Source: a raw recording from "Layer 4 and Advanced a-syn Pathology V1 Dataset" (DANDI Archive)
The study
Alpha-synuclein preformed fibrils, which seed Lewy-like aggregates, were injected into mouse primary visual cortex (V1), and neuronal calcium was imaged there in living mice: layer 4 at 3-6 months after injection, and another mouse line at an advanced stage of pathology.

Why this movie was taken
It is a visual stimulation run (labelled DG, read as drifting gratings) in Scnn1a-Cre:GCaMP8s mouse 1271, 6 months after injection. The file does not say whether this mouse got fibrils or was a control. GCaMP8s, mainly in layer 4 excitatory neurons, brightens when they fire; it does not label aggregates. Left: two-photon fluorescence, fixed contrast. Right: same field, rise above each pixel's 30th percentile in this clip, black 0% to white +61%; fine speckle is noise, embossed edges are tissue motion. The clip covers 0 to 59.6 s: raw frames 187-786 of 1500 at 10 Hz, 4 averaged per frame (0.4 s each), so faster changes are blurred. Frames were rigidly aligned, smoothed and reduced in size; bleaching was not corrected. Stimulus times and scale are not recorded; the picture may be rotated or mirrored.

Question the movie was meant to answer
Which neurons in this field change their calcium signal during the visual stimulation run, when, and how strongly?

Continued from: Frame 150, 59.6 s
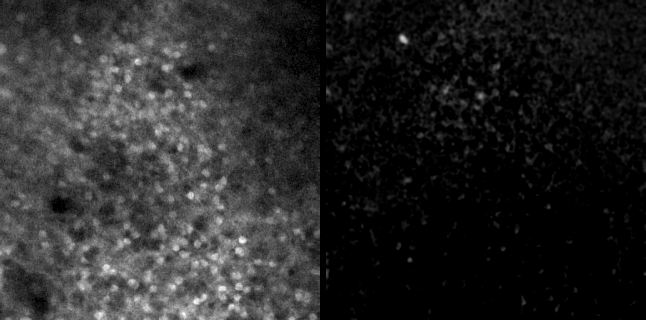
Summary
Layer 4 excitatory neurons fire when thalamic and recurrent excitation outweighs local inhibition. Spikes admit calcium, GCaMP8s brightens, and clearance dims it again. In this clip, firing was mostly sparse and passed between scattered cells, several of which fired again later.

Three neighbouring somata, an isolated cell and one dense-region cell were active at 0.0 s, with other small sets by 4.8-5.6 s. The isolated cell stayed strongly raised until about 18 s. Its close neighbour then dominated, peaking at 20.0 s and staying high from 24.4 to about 28 s; both lost nearly all their rise by about 34 s. Brief bouts followed at 35.2, 36.4, 38.0, 41.6 and 52.0 s, and a last one peaked at 57.2-58.0 s.

A field-wide haze repeatedly surged and collapsed, as at 26.4 s. Neuropil activity may contribute, but darkened somata and near-uniform dimming point to focus or brightness changes too. Similar field-wide jumps occur in a spontaneous run of the same mouse, so they need no grating.

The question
The movie answers this partly. It shows which cells changed and when: the trio (0.0 s, two of them again at 46.0 s), the isolated cell (0 to about 18 s, then declining), the dominant neighbour (16.0, 20.0 and 24.4-28 s), the dense-region cell (0-6, 11.2, 22.8 and 28.0 s), the flank cell (4.8, 11.2 and 36.4 s), the edge cell (8-15 and 19-22 s), an upper-region body (41.6 s), a lower-group cell (52.0 s) and the late cell (57.2-59.6 s). Most labelled somata showed no convincing rise. In other mice about 90% of layer 4 neurons responded to gratings over a full stimulus set (PMC7092962); one minute without stimulus times cannot be compared with that directly.

Strength is only ranked. Many bouts rose by about 30-50%, but the brightest reach the display's +61% ceiling, so their true peaks are unknown, and haze or dimming distorts weak ones. The soma pattern also drifted slowly, so baselines moved. No change can be called visually driven or tuned. With treatment unknown, nothing here bears on pathology.

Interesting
1. Two adjacent neurons stayed active for many seconds, one falling while the other rose at 18-20 s, whereas most bouts lasted under about 2.5 s. This could reflect different tuning, local inhibition or slow calcium handling. The dominant cell's rapid rises and falls are firm; the isolated cell's slow decline continues to the end in raw fluorescence and may be partly focal drift. Align traces to stimulus logs, and record spikes from such cells.

2. Active cells changed constantly, yet at least six fired again after gaps longer than 3 s, some after more than 20 s. Repeats could come from a stimulus returning or from spontaneous firing. Fairly confident that the repeats are the same somata, unsure of the cause. Test whether the repeats follow stimulus identity over the full run, with grey-screen periods and known controls.

3. Haze surges sometimes coincided with somatic rises (26.4 s) and sometimes with darkened somata (36.4 s). Arousal or running could drive both neuropil activity and tissue movement; axial shifts of several microns are known in behaving mice (PMC7318612). Low confidence in that link. Add a calcium-insensitive red label, and record running and pupil size; the same label would separate quieter firing from focal drift.

